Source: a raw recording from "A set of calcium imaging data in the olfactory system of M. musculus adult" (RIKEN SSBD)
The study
In vivo two-photon GCaMP imaging of the adult mouse olfactory system (sensory neuron cell bodies, their axon terminals in glomeruli, and mitral/tufted cells), comparing activity during nasal airflow and during odors at several dilutions.

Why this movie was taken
It is one recording of an odor series, here cinnamaldehyde 1:1000 (dilution inferred from the file name), in a living, tracheotomized mouse with artificial sniffing, one cycle per 0.6 s (inferred). GCaMP3 (brighter when calcium rises) is in mitral/tufted cells, inferred to be dendrites in glomeruli. Both panels show the same 509 x 509 µm field, 1.99 µm per pixel. Left: fluorescence in gray, fixed contrast. Right: dF/F against the mean of 48-53 s; black no change, red +30%, yellow +80%, white +150% or more, blue -25%, cyan -50%. 88 frames, 0.429 s apart, cover 39.9-77.3 s of an 81 s recording. Odor times are not recorded; onset near 55 s is inferred from signal timing in sampled trials of the series, and the offset is unknown. Frames are a 3-frame running mean, blurred, with no motion or bleaching correction. Sniffs are not resolved; fast flicker or banding may be aliasing.

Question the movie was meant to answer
Does calcium signal change across this field around the inferred odor time, and if so where, when and in which direction?

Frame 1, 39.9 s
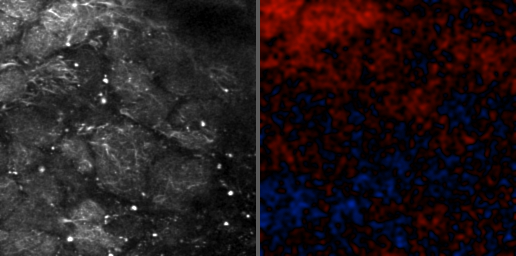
Mitral and tufted cells, the output neurons of the olfactory bulb, send apical dendrites into glomeruli, where the dendrites branch into tufts. The rounded patches of neuropil, many roughly 100 µm across, are probably these glomeruli. Fine bright processes within and between them fit GCaMP3-filled dendrites, while the dark gaps probably hold unlabelled periglomerular cells and vessels. From other work, sensory neurons expressing the same receptor converge on one or a few glomeruli and excite the tufts with glutamate, while local interneurons inhibit the tufts and the sensory terminals. Calcium here can therefore rise or fall. Airflow alone can also drive the system, because sensory neurons respond to mechanical stimulation as well as to odorants. The experiment asks how cinnamaldehyde changes this sniff-driven activity, and in which glomeruli.

About 15 s before the inferred odor onset, the tufts are in their airflow-only state. Calcium signal is modestly above the later reference across the uppermost glomeruli, especially on the left, and slightly below it in the lower left. This pattern spans neighboring glomeruli instead of following single ones, so it may reflect shared sniff-locked drive sampled at different phases as the scan descends, or slow drift. No glomerulus stands out as selectively activated.

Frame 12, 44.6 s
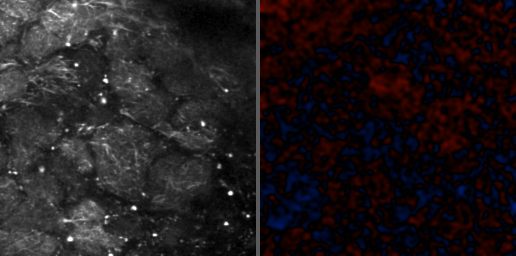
The mitral/tufted tufts are still in their airflow-only state, and their calcium fluctuates weakly with no lasting trend. The raised signal across the uppermost glomeruli, about 15% at the start, is largely gone by 40.8 s and returns only faintly at 44.6 s. A shared rise this brief is a poor fit to slow drift. Two other trials of the same field begin this interval with the same fading rise, so it is probably locked to the protocol: a fixed sniff phase, or the tail of a response to some earlier change in airflow.

The clearest single-glomerulus event is in the glomerulus above the large central one, which stays about 7-10% above reference until 41.6 s and then relaxes. Its mitral/tufted cells may receive stronger airflow drive or be spontaneously active. Beside it, one small patch in the dim neuropil just above the central glomerulus stays 5-9% below reference from about 40.8 to 43.3 s, then recovers. A brief inhibitory episode is possible, but low baseline fluorescence there exaggerates fractional changes. Dendrites and glomerular borders stay in place, so gross tissue movement is unlikely to explain the fluctuations. This sets the background that an odor response must exceed.

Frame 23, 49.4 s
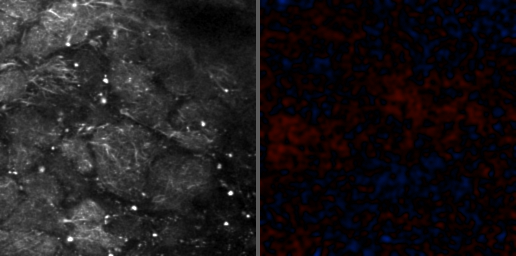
The mitral/tufted tufts remain in the airflow-only state, with brief, weak calcium rises that move among groups of glomeruli and do not build. The clearest is in the bright glomerulus near the lower edge: its tuft signal rises at 45.5 s, is gone by 46.3 s, then returns more weakly at 46.8 and 48.5 s, when neighboring glomeruli also rise. By 49.4 s it is back near reference, while the mid-left glomeruli and those above the large central one are modestly raised.

The recurrence in that glomerulus, roughly every 1.5 s, matches the beat expected from sampling 0.6 s sniffs every 0.429 s. This supports sniff-locked excitation, though spontaneous bursting could look similar. Its 45.5 s rise largely follows one tuft, so the background is not purely regional: some glomeruli may receive stronger airflow-driven input or have more excitable mitral/tufted cells. Nothing yet is sustained enough to suggest odor.

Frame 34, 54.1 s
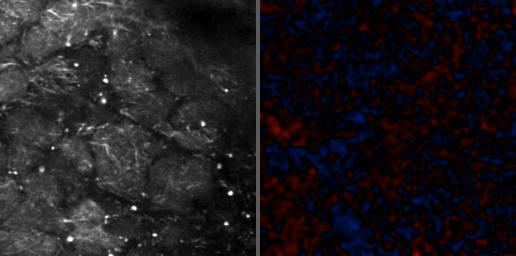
The mitral/tufted tufts still show no odor-like response just before the inferred onset, and their calcium keeps fluctuating weakly around the airflow-only level. The mid-left rise of 49.4 s is gone by 50.2 s and slightly reversed at 51.1 s. Part of that region, near the left edge, is raised again from 52.4 s and is strongest at 54.1 s, but remains within the earlier range.

The bright lower glomerulus dips at 51.1, 52.4 and 54.1 s. At 54.1 s its lower-left neighbors are raised, so these tufts are not simply sharing one signal. Different sniff phases, local inhibition or independent spontaneous activity could separate them.

The dim neuropil above the large central glomerulus is again below reference from about 51.9 to 54.1 s. Its recurrence before odor probably reflects background inhibition or weak-signal fluctuation. Because most of this interval lies inside the reference window, small average deviations are partly built in.

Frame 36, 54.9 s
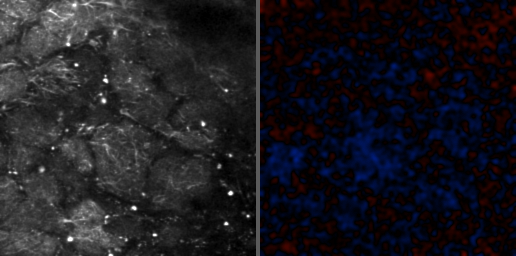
Mitral/tufted tufts across the middle of the field now share a weak fall in calcium, while no glomerulus shows odor-like excitation. The large central glomerulus, near reference or slightly raised at 54.1 s, is below it by 54.9 s, especially in its upper part, and glomeruli to its right dip too. A mid-left group was already falling at 54.1-54.5 s and stays low, while the lower-left rise fades.

The fall crosses glomerular borders, so it is more likely a shared loss of drive than inhibition confined to one glomerulus. A trough in sampled sniff-driven input fits, since the uppermost tufts, scanned earlier in each frame, are slightly raised. Early odor-evoked inhibition through periglomerular and short-axon cells is possible this close to the inferred onset, and the running mean may blend in slightly later activity. The dip is still shallow and new in the center; only persistence or deepening would favor an odor effect.

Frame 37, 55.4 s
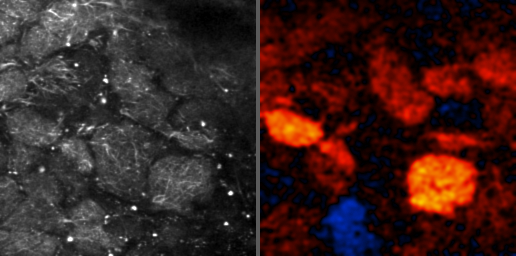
Mitral/tufted tufts switch abruptly into a glomerulus-specific response, probably to cinnamaldehyde, within about one sniff. Calcium rises most in the glomerulus right of the large central one and in a mid-left glomerulus, each about 50% above reference, and the tuft dendrites brighten in the raw signal. Weaker rises of about 15-25% fill several glomeruli above and to the right, and a small one beside the mid-left responder. These rises stop at glomerular borders, as expected if sensory axons of differently tuned receptors release different amounts of glutamate onto each tuft.

The bright lower glomerulus falls by roughly 12%, beyond its earlier dips of about 4%. It had shown airflow-linked rises, so it probably had ongoing activity to lose; periglomerular and short-axon inhibition, or an odorant block of its own receptor neurons, could remove it. The large central glomerulus returns near reference, so its 54.9 s dip was probably background rather than early odor inhibition. Opposite signs in neighboring glomeruli argue against movement or a uniform airflow change.

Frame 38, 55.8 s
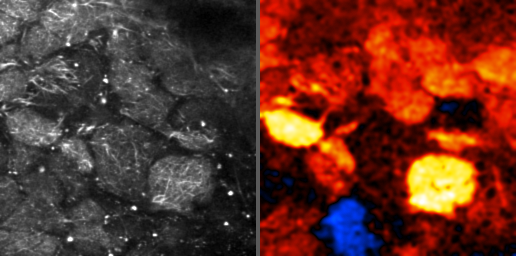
The mitral/tufted response strengthens and spreads to more glomeruli, while its selectivity persists. The two leading glomeruli, right of the large central one and mid-left, now reach roughly 80-120% above reference, and their tufts brighten further in the raw signal. The weaker responders rise to about 30-60%, and calcium also climbs in upper glomeruli that had barely moved at 55.4 s, including the upper-right one and the upper-left one with coarse dendrites. These late joiners probably receive weaker or slower sensory input, or lateral and feedforward excitation through external tufted cells. The running mean stretches a sudden onset, so part of this build-up is averaging plus GCaMP3's own lag.

The bright lower glomerulus falls further, to about 20% below reference, so its suppression deepens alongside excitation elsewhere. That fits interneuron inhibition scaling with bulb activity, though an action of the odorant on its receptor neurons remains possible. The large central glomerulus begins only a weak rise, under 10%, and the dim glomerulus above the right-hand leader stays at reference, so neither excitation nor inhibition is uniform across neighbors.

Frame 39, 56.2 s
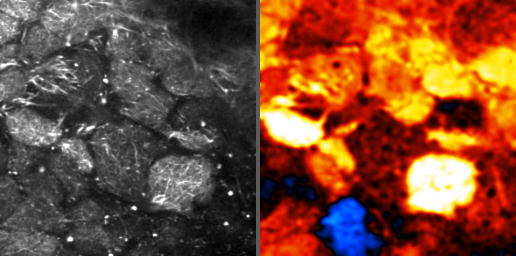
The mitral/tufted excitation keeps climbing and recruits most of the upper field, while the suppressed glomerulus nearly levels off. Tufts in the two leading glomeruli reach about 150% above reference, where the dF/F display saturates, and the weaker upper and right-hand responders roughly double, to about 50-90%. Continued sensory glutamate release over successive sniffs, amplified by external tufted cells, probably drives this, with GCaMP3 lag and averaging still adding to the ramp.

In the upper-left glomerulus, the coarse dendrites rise more than the neuropil around them. Either some mitral/tufted cells there are driven harder, or thick dendrites are less diluted by unresponsive neuropil.

The bright lower glomerulus levels off at 25-27% below reference. This weakens my idea that its inhibition simply scales with bulb activity, although its calcium may already be near its floor. The large central glomerulus has now joined weakly, at about 15% above reference across its tuft, far below its neighbors. Weak sensory input, lateral excitation or out-of-focus light from active tissue could supply that. The dim glomerulus above the right-hand leader stays within about 5% of reference despite bordering strong responders, so excitation does not spill over indiscriminately.

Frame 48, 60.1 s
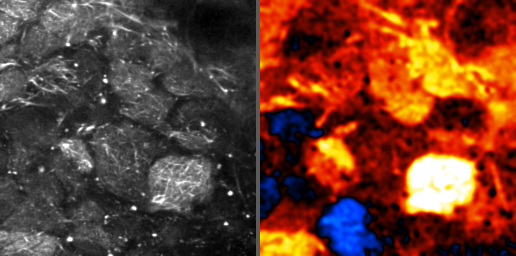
The mitral/tufted response passes its field-wide peak near 57 s and shifts to glomerulus-specific time courses. The mid-left leader collapses from about 150% above reference at 56.2 s to near it by 58.8 s, then stays slightly below from 59.7 s, its tuft fading in the raw signal. Its signal falls with a time constant of only about 0.6 s, so its drive is cut off rather than tapering. The other leader peaks near 185% and is still around 160%, and the mid-left glomerulus's small neighbor remains active, so odor offset alone cannot explain the collapse. Adaptation or depolarization block of its receptor neurons, presynaptic inhibition of their terminals, or delayed periglomerular inhibition of the tuft are candidates; the undershoot suggests that airflow-driven activity is lost too.

Upper-right glomeruli peak near 57.1 s, then decline only partly. The large central one peaks then too, at only about 25%. In the upper-left glomerulus, the coarse dendrites stay active as the surrounding neuropil fades. The lower-left corner glomerulus peaks later, at about 85% near 58 s, probably reflecting slower input or network recruitment.

The bright lower glomerulus stays about 25% below reference while excitation wanes elsewhere, further weakening the idea that its inhibition simply tracks total bulb activity.

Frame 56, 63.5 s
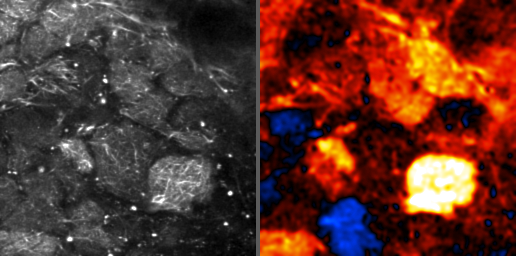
Mitral/tufted tufts settle into a slow, unequal decline, with no common shutoff to suggest abrupt odor removal. The remaining leader keeps sinking from its early peak, to about 140% above reference, yet it remains by far the most active. The lower-left corner glomerulus fades more clearly, to roughly 45-50%, and the upper-left coarse dendrites weaken. The upper-right group and the small mid-left responder decline only modestly. The mid-left leader's earlier collapse, within about 2 s, shows that the indicator can fall much faster than this, so these tufts probably still receive sensory glutamate, tapering through receptor-neuron adaptation, presynaptic inhibition or slow odor clearance.

The collapsed mid-left leader stays suppressed, but the bright lower glomerulus begins to ease, from about -25% to nearer -19%. Its suppression weakens slowly as the excited tufts fade, as expected if inhibition or receptor-neuron block relaxes, and it was not fixed at a calcium floor. The dim glomerulus above the leader loses its weak rise and turns patchy around reference by 63.5 s; lost network excitation could explain this, so it is weak evidence for new inhibition. A small lower-left tuft that had not responded creeps up to about 5%, still hardly beyond background.

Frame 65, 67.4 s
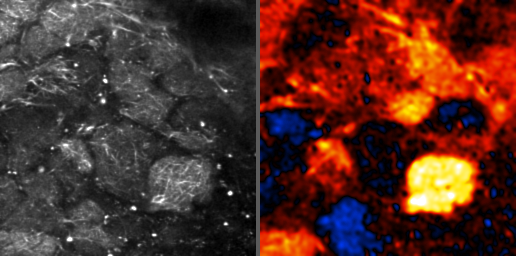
Mitral/tufted excitation continues its slow decline, then most responding tufts lose calcium together at the end. The remaining leader weakens only slowly until about 67.0 s. By 67.4 s it has dropped to about 105% above reference, with only its lower-left part still higher. Over that same last step the small mid-left responder falls from about 55% to 40%, the upper-right group fades, and the large central glomerulus loses its weak excitation and sits at reference.

A drop crossing glomerular borders points to shared input. A sampled sniff trough is possible, as suggested for the brief central dip at 54.9 s, but this step is much larger in the excited tufts, so the start of odor withdrawal is at least as likely; only persistence would separate them. The glomerulus above the central one, at the lower end of the upper-right group, holds near 65%, so the loss is not uniform.

The collapsed mid-left leader remains slightly below reference, while the bright lower glomerulus keeps easing, from about -19% to -15%, so its suppression is slowly lifting. The small lower-left tuft creeps to about 8-10%. The dim glomerulus above the leader fluctuates around reference, which still does not establish new inhibition.

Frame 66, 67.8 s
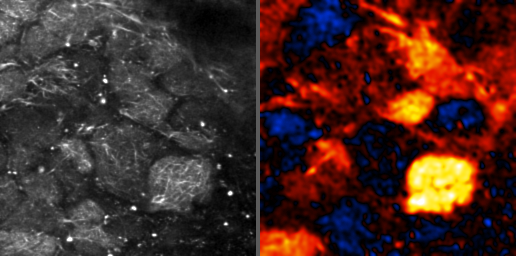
Mitral/tufted activity is now rebalancing between glomeruli, with excitation lost in the upper field while one suppressed tuft recovers quickly. A glomerulus near the upper edge, close to reference at 67.4 s, falls to roughly 10-15% below it, and the low signal stops near its border, so its tuft probably lost excitatory drive or came under local inhibition. The neuropil of the upper-left glomerulus fades further, and the dim glomerulus above the leader is now more evenly below reference, making real suppression there more plausible.

The bright lower glomerulus moves the other way, its deficit halving from about 15% to 7% and turning patchy. Its slow easing has become abrupt, as if its suppressor were being withdrawn. The small lower-left tuft rises to about 14%. A few single processes gain calcium as well: one beside the small mid-left responder, one coarse process in the upper left, and the thick dendrite along the lower border of the glomerulus above the central one.

The leader drops again, to about 95%, while the strongest upper-right tuft holds. Two other trials of this field make the same opposite changes at the same moment, which favors a timed event such as odor withdrawal over chance fluctuation.

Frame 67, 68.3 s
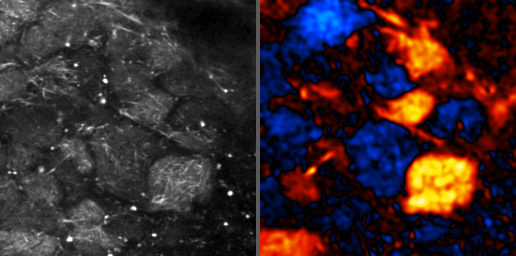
Mitral/tufted tufts now swing toward an off-like state: weakly driven glomeruli drop below their airflow-only level, while the strongest responders lose calcium but stay active. The large central glomerulus, patchy at 67.8 s, falls to about 10% below reference across nearly its whole tuft. The upper-edge glomerulus deepens to roughly 30% below, and a glomerulus beside the upper-right group reverses from slightly raised to suppressed. Far-left upper tufts also slip under.

The decline has now continued beyond the brief dip at 54.9 s, so a sampled sniff trough alone is less likely. Odor withdrawal is more plausible, with lingering inhibition exposed as excitation wanes; a reduced sniff drive would also lower these tufts. The leader falls from about 95% to 75% in one step, which fits drive being removed.

The bright lower glomerulus has recovered close to reference, so whatever suppressed it is probably lifting as others gain suppression. That argues against purely global loss of airflow. Some cells are newly excited: beside the fading small mid-left responder, a single process brightens from about 45% at 67.4 s to 65%, and the small tuft at its lower end reaches 17%. The thick dendrite bordering the glomerulus above the central one gains too. Release from inhibition, or a receptor-specific off-response, could drive them.

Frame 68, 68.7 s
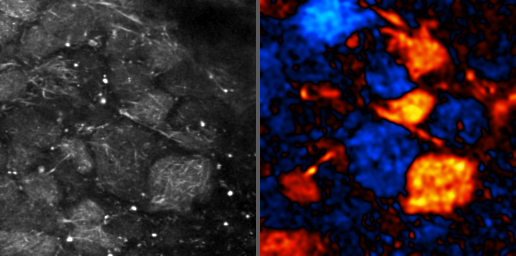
Mitral/tufted tufts hold the off-like pattern for another step, with suppression persisting while excitation drains away. The large central glomerulus is about 13% below reference and the upper-edge one deepens to nearly 40% below, which further weakens a brief sniff trough as the cause, although averaging still links these frames. Odor withdrawal with lingering inhibition remains the better guess.

The leader falls from about 75% to 55%, the third large step in a row, and the lower-left corner and strongest upper-right tufts drop too. This is a shutoff, smoothed by the indicator, rather than the slow decline seen during the response. The glomerulus above the central one still holds near 70%.

In the upper-left glomerulus, the neuropil falls to around reference, while a few coarse processes stay active. The thin process beside the small mid-left responder, the small tuft at its lower end (now about 20%) and the thick border dendrite keep their gains or increase. That tuft lies well outside its pre-odor flicker, so this is new excitation of particular cells. The collapsed mid-left leader begins to return, from about 10% to 4% below reference, still within background range.

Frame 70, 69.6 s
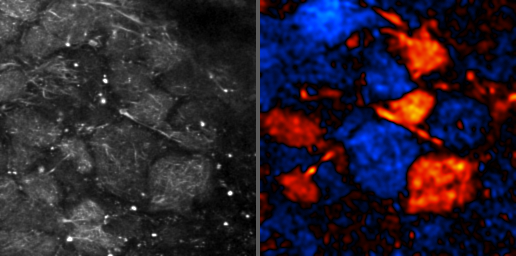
Mitral/tufted tufts move further into the off-like state: odor-excited glomeruli lose calcium quickly while the collapsed mid-left leader switches on again. The right-hand leader falls from roughly 55% to 30% above reference within 0.9 s, the glomerulus above the central one now weakens too, and the lower-left corner tuft drops from about 20-30% to near or just below reference. These continuing losses strengthen odor withdrawal.

Against this trend, the mid-left glomerulus near the left edge crosses reference by 69.1 s and reaches about 20% by 69.6 s, brightening in the raw signal. Its outline matches that of the early leader that collapsed by 58.8 s, so the same tuft is activated twice. Rebound from inhibition, returning airflow drive, or receptor neurons escaping adaptation or block as odor clears could explain it. Pre-odor flicker there reached only about 5%. A short process at the right edge also climbs slightly, to about 40%, as its surroundings go quiet.

The thick dendrite bordering the glomerulus above the central one reaches about 50% while the tuft beside it fades, so its own calcium has risen; slow clearance cannot explain that.

The upper-edge glomerulus recovers slightly, while the central one stays suppressed, so inhibition, or lost drive, probably resolves at different rates in each glomerulus.

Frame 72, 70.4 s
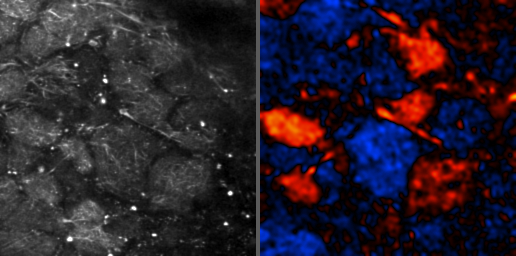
Mitral/tufted tufts continue into the off-like state, with odor-driven calcium draining from the main responders while the reactivated mid-left glomerulus strengthens. The leader falls from about 30% to a patchy 12-14% above reference in 0.9 s. Since 68.3 s it has decayed with a time constant near 1.2 s, about twice as slow as the mid-left leader's earlier collapse, so its sensory drive probably tapered off over a few sniffs, with indicator decay adding to the tail. The glomerulus above the central one halves to about 25-30%, while the thick dendrite along its lower border loses little of its recent gain, so that dendrite's cell is probably still being driven.

The left-edge glomerulus doubles to about 40%, far beyond its pre-odor flicker, and its tuft brightens in the raw signal. This supports a renewed response, through release from inhibition or a receptor-specific input, over background.

Suppression is redistributing: the upper-edge glomerulus and the one beside the upper-right group move toward reference, the central one stays low, and the formerly excited lower-left corner falls to roughly 12% below reference. Such a sign reversal suggests that inhibition or receptor-neuron adaptation outlasts excitation there.

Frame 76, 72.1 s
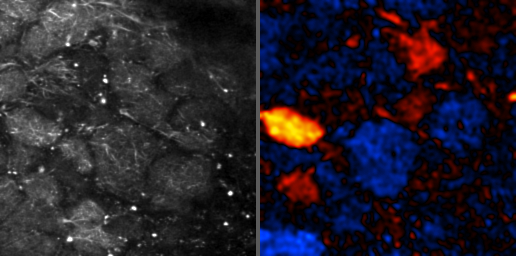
Mitral/tufted tufts complete most of their return from odor excitation while the left-edge glomerulus still gains calcium. The leader passes from a patchy 12-14% above reference to it by 72.1 s. The glomerulus above the central one fades to about 10%, and its thick border dendrite now falls too, to about 20%, so that dendrite's off-response was transient. The strongest upper-right tuft declines less.

The left-edge glomerulus climbs to about 65%, and its tuft brightens in the raw signal. A rise lasting some 3 s, about five sniffs, suggests sustained drive more than brief rebound. Because this is the mid-left leader that collapsed early in the response, its sensory neurons could be escaping adaptation or depolarization block as odorant clears, passing again through a concentration they can signal. Loss of an inhibitory input that had silenced the tuft would look the same here.

The lower-left corner deepens to roughly 20% below reference, and the dim glomerulus above the leader is more evenly suppressed, by about 9%. The central one is little changed, so suppression still follows local time courses. The small lower-left tuft keeps part of its late rise, at about 16%.

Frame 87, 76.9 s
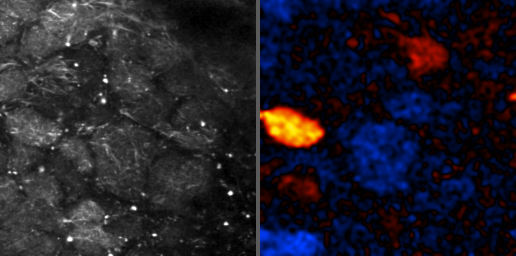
Mitral/tufted tufts settle into a slow aftermath in which excitation persists strongly in only one glomerulus. The left-edge glomerulus holds at about 65-75% above reference from 72 s with little decline. Having now lasted nearly 8 s, about 13 sniffs, this further weakens brief rebound and exceeds GCaMP3's decay. Its tuft probably receives renewed sensory input, from residual dilute odorant or airflow acting on neurons freed from adaptation or block, though lasting disinhibition could contribute.

The glomerulus above the central one reverses sign: its weak excitation is gone by 73.9 s, it sits about 6% below reference at 75.2 s and 7-9% below by 76.9 s. Like the lower-left corner, it follows excitation with suppression, as expected if sensory adaptation or lingering inhibition cuts airflow drive.

Meanwhile the dim glomerulus above the former leader recovers toward reference, whereas the central one eases only slightly and the corner stays near 18% below. Their staggered recovery argues against bleaching as the main cause. The remaining upper-right excitation fades slowly, as does the late rise in the small lower-left tuft.

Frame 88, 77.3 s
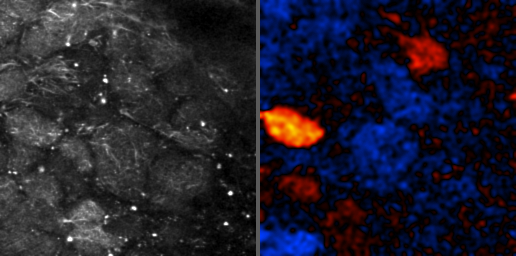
Mitral/tufted tufts stay in the slow aftermath, with only small changes over this last step. The left-edge glomerulus eases from about 65% to roughly 50-55% above reference across its whole tuft. Its drive may be starting to wane, but one step cannot show that, and the upper-edge glomerulus dips by several percent at the same time, as a sampled sniff trough might produce.

The bright lower glomerulus, near reference since 68.3 s after its long suppression, is now about 5% above it. That resembles its pre-odor airflow-linked rises, so its suppression was reversible and its ongoing drive has probably returned. By contrast, weak suppression extends into the tuft just above the already suppressed one over the central glomerulus, while the central and lower-left corner glomeruli remain low and the upper-right tuft keeps weak excitation.

The field therefore answers the question with excitation, suppression and a second, late rise, each largely confined to particular glomeruli. Receptor input and local inhibition probably both shape this, but calcium in the tufts alone cannot separate them.

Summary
Mitral/tufted cells gather sensory input through dendritic tufts in glomeruli, where local interneurons can also inhibit them. Before 55 s, the tufts showed weak fluctuations, probably sniff-linked. At 55.4 s, calcium rose sharply in two leading glomeruli, weakly in several others, and fell in the bright lower one. Excitation spread and peaked near 57 s, then time courses diverged. The mid-left leader collapsed by 58.8 s and stayed slightly suppressed, while the other leader declined slowly but remained above 100% until about 67 s. From 67.4 s, excitation drained and suppression appeared in the central and upper tufts, suggesting odor withdrawal. The bright lower glomerulus, whose suppression had slowly eased from about 62 s, recovered by 68.3 s, and a few single processes gained calcium. The late-rising left-edge glomerulus has the same outline as the collapsed mid-left leader. It switched on again from 69.1 s, reached about 65-75%, and stayed active. Receptor-specific sensory drive, adaptation and local inhibition probably combine to produce these patterns.

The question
Yes, calcium changes around the inferred odor time, in both directions and largely within glomerular borders. The movie answers where, when and in which direction clearly, but the link to odor only partly. The 39.9 s frame shows broad, weak background. At 55.4 s, the two leaders are about 50% above reference and the lower glomerulus about 12% below, reaching 25-28% below by 57 s. At 63.5 s, one leader is still near 140% and the other suppressed. At 69.6 s, new suppression coexists with fading excitation, and 77.3 s shows one strong late response. Two other cinnamaldehyde trials of the same field repeat this sequence, with onset and the 67-68 s switch at the same times, so it is locked to the trial rather than spontaneous. Odor times are unrecorded and none of these trials is a blank control, so the cause remains inferred.

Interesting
1. The mid-left glomerulus goes on, off and on again, in all three trials. The sequence is certain; the cause is not. Its collapse, with a time constant near 0.6 s, means its drive was cut off. Its sensory neurons may adapt or enter depolarization block, then escape as odor clears, or inhibition may silence the tuft. Earlier work describes fast, peripheral adaptation of glomerular responses at high odor concentration in rats [PMC4585128], while a model and imaging of mitral/tufted glomeruli show that inhibition can reduce responses as concentration rises [PMC11908152]. Imaging the sensory terminals across dilutions with logged odor times would help: lower doses should remove the collapse if block causes it, and the terminals should stay active if inhibition does.

2. The bright lower glomerulus is suppressed for about 12 s, easing slowly from about -25% to -15% before a rapid recovery. Suppression is clear; an odorant block of its receptor neurons versus local inhibition is open. Compare its sensory terminals and tufts, with GABA receptors blocked locally.

3. At 67.4-69.6 s, a thin process beside the small mid-left responder, the small tuft at its lower end, and a thick dendrite bordering the glomerulus above the central one gain calcium while nearby tufts lose it. The dendrite rises from about 15% to 50%, so slow clearance cannot be the reason, and the rise repeats in both other trials. These cells probably have an off-response, through release from inhibition or input from another glomerulus, but which cells they are is unknown. Sparse labeling with faster imaging or somatic recordings would identify them.

